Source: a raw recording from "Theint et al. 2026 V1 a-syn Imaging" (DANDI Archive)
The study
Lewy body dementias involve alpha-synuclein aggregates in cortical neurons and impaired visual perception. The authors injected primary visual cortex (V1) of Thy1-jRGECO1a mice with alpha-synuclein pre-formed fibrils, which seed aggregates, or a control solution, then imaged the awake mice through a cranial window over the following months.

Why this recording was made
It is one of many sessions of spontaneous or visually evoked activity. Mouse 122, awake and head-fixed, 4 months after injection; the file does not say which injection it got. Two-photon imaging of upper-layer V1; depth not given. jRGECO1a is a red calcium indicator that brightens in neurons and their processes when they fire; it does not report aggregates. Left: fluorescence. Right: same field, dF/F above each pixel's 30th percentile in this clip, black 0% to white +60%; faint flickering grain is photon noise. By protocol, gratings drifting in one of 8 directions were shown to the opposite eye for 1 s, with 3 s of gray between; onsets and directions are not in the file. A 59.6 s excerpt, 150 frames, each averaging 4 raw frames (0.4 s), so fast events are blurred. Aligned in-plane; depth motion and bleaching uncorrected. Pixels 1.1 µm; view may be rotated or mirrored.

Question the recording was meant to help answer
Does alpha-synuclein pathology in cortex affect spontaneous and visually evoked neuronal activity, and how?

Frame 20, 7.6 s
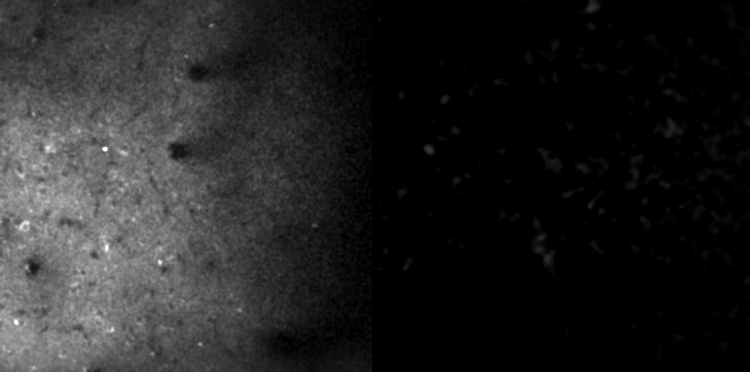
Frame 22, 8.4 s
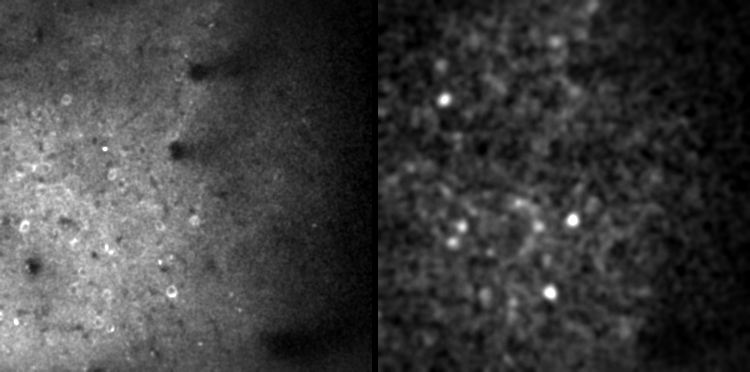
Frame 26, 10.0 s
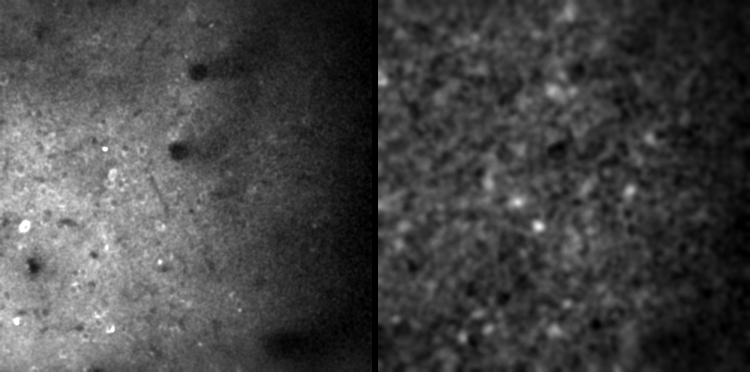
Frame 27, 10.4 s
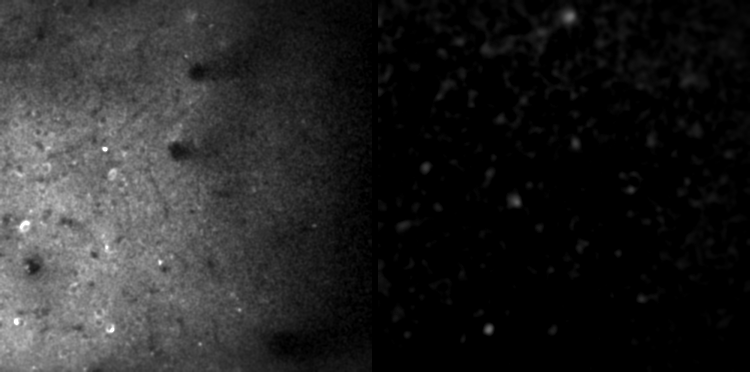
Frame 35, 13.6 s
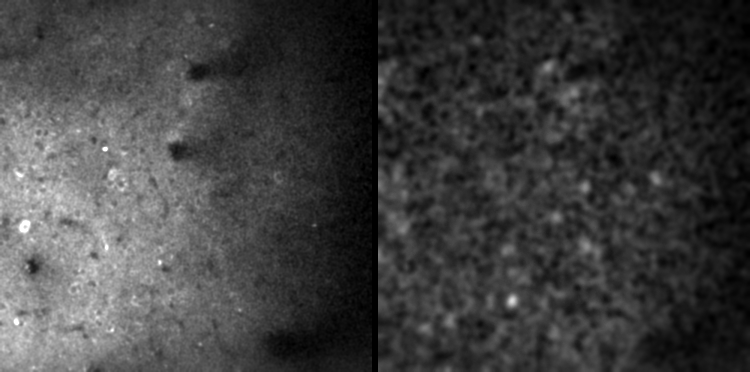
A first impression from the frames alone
A neuron that lights up when the rest of the patch is silent. Seen: this soma is active at 7.2, 15.2, 54.8-56.0 and 59.2 s, each time within a patch-wide low, and at 15.2 and 54.8 s it is nearly the only site lit. Three onsets fall at the same point of a 4 s cycle (7.2, 15.2, 59.2 s) and the fourth is one step earlier. Inference: it could be an OFF or gray-period neuron, or a cell released from inhibition as the network goes quiet. Lows at 10.8, 18.8, 42.8 and 50.8 s pass without it. Black surroundings also make a weak cell easier to see, so its absence from rises must be measured.

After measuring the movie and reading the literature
One V1 cell brightens in deep patch-wide lows
In one minute of recording from a mouse on a moving-stripes protocol, one nerve cell in visual cortex stood out in 5 of 13 dips of the surrounding patch and in none of 13 peaks; why is untested, though cells that prefer the blank gaps between stimuli are already known.

In this one-minute clip, one upper-layer V1 soma brightens in 5 of 13 patch-wide lows and in 0 of 13 highs. That is the claim kept. Eight lows pass without it, so a quiet patch is not sufficient.

What is seen is solid. Its four largest raw rises, 22-34%, fall at 7.2, 15.2, 54.8 and 59.2 s, with the patch 6-12% below baseline. The change is soma-sized, is not motion, and is missing from equally deep lows without events. Darkness does not merely reveal a weak cell: its smallest main event, added to 25 bright frames, was detected in all 25, while the real trace there peaks at 3.9 SD, just under threshold. Shifting all cells together and allowing for picking the most extreme gives p 0.007-0.013 across five subtraction strengths.

Several measurements weaken the reading. A stricter shift by whole cycles cannot go below 0.067 and stops there, with phase explaining part of the link. The simple count test is only p 0.039. Uncorrected traces are too noisy for event detection. The 10.8 s rise needs strong subtraction. No cell in five other movies qualifies.

A ring-shaped soma 143 µm away shares three lows, and the traces correlate at 0.54 beyond the patch signal. But it alone reaches only family-wise p 0.08 at the standard correction, and a large raw rise of it falls in a high. It is a lead.

The cause is untested. The patch repeats every 4.0 s, the trial length, and five of six onsets fall 2.8-3.2 s into that cycle, after the population response collapses. An offset or gray-preferring cell is the best guess, at about 45%. Yet stimulus times are absent, and inferring them from raw frame numbers fails in two movies. The events cluster at 7-16 and 54-60 s and in the deepest lows, as a behavioural state or release from inhibition would also predict.

The picture is a single plane, not a projection. Averaging four raw frames cannot create a local rise within a dip, but it can merge two successive events into one 0.4 s frame, so order is unknown. The excerpt is 600 of 1500 raw frames; how the cell behaves in the rest is unseen and could weaken the pattern.

Gray-selective layer 2/3 cells, 9.4% of 1368, are already reported in PMC10849505. What remains is one cell's coincidence with deep lows. The source paper could not be opened. The injection is unknown, so nothing here bears on synuclein.

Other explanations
Behavioural state, blink or eye movement that deepens the low and drives the cell (about 25%): for, events cluster at 7-16 and 54-60 s and in the deepest lows, and a second cell partly shares them; against, deep low at 18.8 s without it, and one cycle phase; no behaviour data.
Release from inhibition, or an inhibitory cell contributing to the low (about 12%): for, 5 of the 6 deepest lows; against, a single cell type is not identified and Thy1 lines label mainly pyramidal cells (established knowledge). Order cannot be resolved in 0.4 s frames.
Grating-driven cell, with the low falling during the grating (about 13%): stimulus times unknown.
Chance selection from one minute (about 5%): family-wise p 0.007-0.013, but the cycle-preserving shift reaches only 0.067.
Over-subtraction, motion, visibility or display (under 3%): raw rises, radial profile, matched lows and injection test argue against.

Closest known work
Nearest opened: PMC10849505 (passages read): two-photon layer 2/3 V1, awake mice; 129 of 1368 cells (9.4%) gray-selective on day 0, 10.3% on day 5; a subpopulation active about 300 ms after gray onset. Same: upper-layer cells preferring the gray gap. Differs: known timing, 800 ms gray, many trials. Left as new: only that one cell's events coincide with deep patch-wide lows, which the passages read do not report.
PMC6557841 (passages read): SST subgroup active but uncoupled from neighbours; uncoupled is not low-active.
PMC8643497 (passages read): synuclein seeding and cortical dysfunction; no OFF cells in passages read.
PMC6971207 (passages read): familiarity lowers layer 4 calcium responses; different phenomenon.
Not opened, abstracts only: PMC12369306 (rebound after optogenetic inhibition), PMC13171287 (soloists and choristers in macaque), PMC7591255 (VIP cells suppressed by most stimuli).

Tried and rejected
Additive light leak (modulation scales roughly with local brightness, 12-24%). Motion and frame-wide change. Over-subtraction for the main cell. Visibility in bright frames. Repeated frames: smallest frame-to-frame change is 25 counts, median 30. Timing from raw frame numbers: inconsistent across movies. Third partner at x 165, y 56: residual correlation 0.48, but its largest raw rises fall outside lows. Correction to my first draft: the partner distance is 143 µm, not 157.

